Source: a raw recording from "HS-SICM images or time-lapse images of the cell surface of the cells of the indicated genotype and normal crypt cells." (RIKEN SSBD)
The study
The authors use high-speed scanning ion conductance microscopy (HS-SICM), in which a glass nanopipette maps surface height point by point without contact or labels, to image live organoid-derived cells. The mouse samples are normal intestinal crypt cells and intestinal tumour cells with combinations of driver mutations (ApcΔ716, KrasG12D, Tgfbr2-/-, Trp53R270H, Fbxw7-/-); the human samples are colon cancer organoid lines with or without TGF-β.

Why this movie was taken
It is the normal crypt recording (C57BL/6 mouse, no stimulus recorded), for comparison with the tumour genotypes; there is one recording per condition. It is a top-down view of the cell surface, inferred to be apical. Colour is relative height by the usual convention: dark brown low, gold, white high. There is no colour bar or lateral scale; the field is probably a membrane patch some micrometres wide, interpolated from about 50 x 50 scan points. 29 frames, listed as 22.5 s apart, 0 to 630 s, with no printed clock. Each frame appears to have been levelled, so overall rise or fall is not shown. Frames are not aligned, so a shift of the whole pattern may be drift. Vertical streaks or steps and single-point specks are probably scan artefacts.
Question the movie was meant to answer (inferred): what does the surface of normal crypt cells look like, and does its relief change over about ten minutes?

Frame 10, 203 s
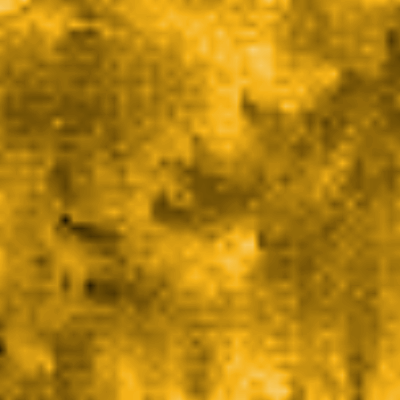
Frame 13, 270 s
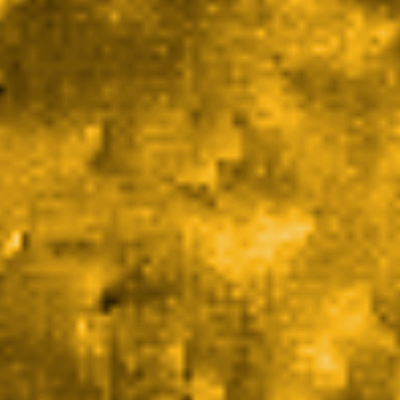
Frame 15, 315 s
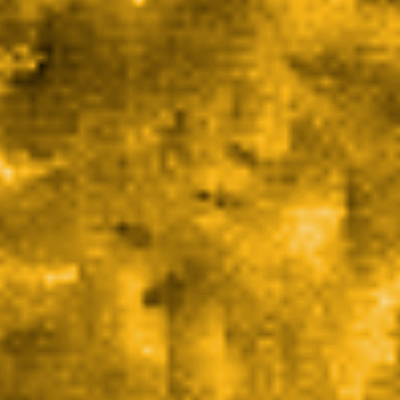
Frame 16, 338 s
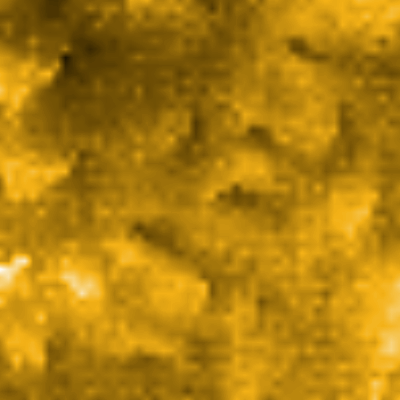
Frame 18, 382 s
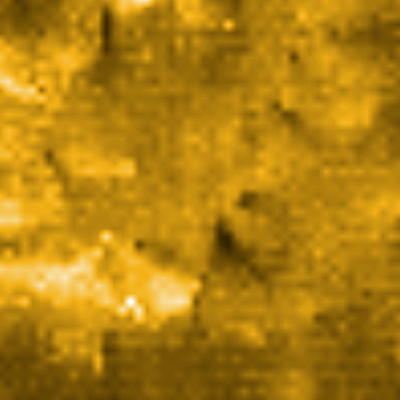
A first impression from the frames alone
Pits and slits that open and close separately lie on one long-lived diagonal line, a possible hidden cell border or cortical seam. Seen: at 225 s the ridge notch, central hollow and left creases form an oblique row. At 315 and 338 s four small slits remain on a similar row, most slanting the same way. At 360 to 405 s a row is still recognisable but steeper. Each member widens, fills or sharpens at its own time, while the alignment outlasts any one opening. The notes follow these as separate depressions and report no continuous border. Known: epithelial junctional belts and cortical actin cables can hold the surface down along a line. Inference: the slits may be the visible parts of one anchored seam, which would explain why low places return where they had filled. The lowest member's identity is uncertain between 338 and 382 s, and a row of four can arise by chance.

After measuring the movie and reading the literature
Surface slits line up loosely, not a seam
In one film of one patch of normal gut cell surface, a few small slits form a rough slanting row for some minutes, but randomly scattered pits would usually give a row as good, and in 27 of 35 checks the ground between neighbouring slits was not low, so the film gives no support for a hidden cell border, although it cannot rule out a shallow one.

The tests that would settle this, a junction or actin label and raw heights, cannot be run. Everything below is one recording of one patch of normal crypt cell surface, followed through five hand-seeded pits.

The depressions are real: their depths exceed point noise and they travel with the relief. Their depths rise and fall without obvious synchrony.

The single lasting line is weaker than described. Notch, hollow and both creases miss a common line by 1.6-3.4 grid points. Random pits at the observed density contain a quartet as straight and long in 83-100% of simulations, in 11 of 11 frames, and in 63-100% when required to persist through frames 11-17. The lower crease slides past the upper one, though its identity is uncertain at 338 s. An automatic count found no excess of straight quartets in any of 15 normal frames.

Some results favour the reader. Leaving out the upper crease, notch, hollow and lower crease stay within 1.55 points of a line in 9 of 9 frames; chance gives such a triple in 45-96% of simulations. A tighter row of four, including a slit that appears later, lasts from 292 to 360 s; chance is 1.6% with six candidate pits, 20% with ten. Aligned projections rank two of the lines in the lowest 3-10%, but the pits themselves lie on those lines, and an injected groove hardly registered.

A continuous seam should keep the ground low between openings. Leaving aside the adjacent crease pair, 27 of 35 gaps are at or above the local mean and 2 of 35 are below -0.5 SD; the crease pair itself is partly bridged, 4 of 9. Gaps are no lower than between random pits. The measure falls with a deep injected groove, but a groove one SD deep leaves the highest gap positive, so a shallow or broken seam is not excluded. Separate anchor points would not be caught by this test.

The member slits mostly lie across the tight row: 17 of 20 detections at 120-180 degrees, against a row at 53-70. These are repeat views of five tracks. A stack of parallel creases is possible, not shown. One-sided steepness in this movie may shape the slits.

The four tumour movies show no similar row by eye, and straight quartets exceed chance in 2 of 50 of their frames. They are other genotypes without replicates.

The nearest opened work reports single membrane pits that close and re-open (PMC5953504); SICM can image junctions (PMC3544149). Only the alignment would be new, and it is not better than chance here. Cause remains untested.

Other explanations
1. Cell border or continuous cortical seam: about 5%. For: loose persistence; low projection rank for A/B/C/D and E/B/D. Against: only 2 of 35 gaps outside the crease pair are below -0.5 SD. The measure responds to an injected groove: at depth 80 (about two SD) the E-B gap falls from +0.85 to -0.28 and A-B from +0.43 to -0.77, but at depth 40 E-B stays at +0.29. So a shallow or intermittent groove is not excluded.
2. Discrete anchors along a hidden line: about 6%. For: A/B/D 9 of 9 frames and E/B/D 6 of 6. Against: spacings change and the row rotates; chance 0.06-0.96 depending on row and candidates. Gap height does not test this rival.
3. A short stack of parallel creases crossing the row, as in local compression or shear: about 9%. For: 17 of 20 detections at 120-180 degrees. Against: five tracks viewed repeatedly, not 20 slits; no force or actin measured.
4. Scan, probe or processing artefact giving the apparent slit shapes: about 5%. For: one-sided low surround in this movie (right -1.05, left -0.06) and one-sided steep falls. Against: the slits travel with the relief and their axis differs from other lows in the same frames.
5. Endocytic pits: under 2%. No lateral scale or label; elongated slits and wide hollows rather than round pits.

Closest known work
NEAREST: PMC5953504 (opened by passages), live HS-AFM of COS-7 cells: membrane pits close by a neighbouring swelling, in two steps, or re-open near the same place (re-opening in more than 10% of events). Same: single depressions open, fill and re-open over tens of seconds. Differs: clathrin-labelled pits of 150-400 nm, no alignment. What would be left as new is only the alignment, and that is not better than chance here.
PMC3544149 (opened): SICM review saying that junctions, microvilli, ridges made of microvilli and endocytic pits can be imaged on live epithelial cells. No row of intermittent slits as a border in the passages read.
PMC6593877 (opened): SICM with fluorescence of clathrin pits, lifetimes about 85-133 s; different cells, no rows.
PMC13087940 (opened): SICM review, microvilli and dorsal ruffles; no aligned slits in the passages read.
PMC13334630 (opened): SICM-OPM, clathrin pit with a protrusion before closure; no rows.

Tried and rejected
- Locally aligned projections: underpowered. An injected groove of about one SD moved the A/E/B/C line only from rank 0.30-0.45 to 0.11-0.22. The low ranks of A/B/C/D and E/B/D favour the reader but include the pits themselves. A first version crashed.
- Depth synchrony: none found, no positive control.
- Pre-named-triple chance for E/B/D (0.005-0.007): replaced by chance over all triples, 0.06-0.32.
- Could processing have made the row? Block averaging and band-pass filtering can shift a minimum by about a point, and hand seeding can favour straight rows, which would help the reader's claim rather than mine. Band-passing sets the local mean to zero and can raise ground between two nearby pits, which helps my gap result; random pit pairs with the same filter are the control. Frame levelling removes tilt and absolute height. The slits are visible in unfiltered frames.

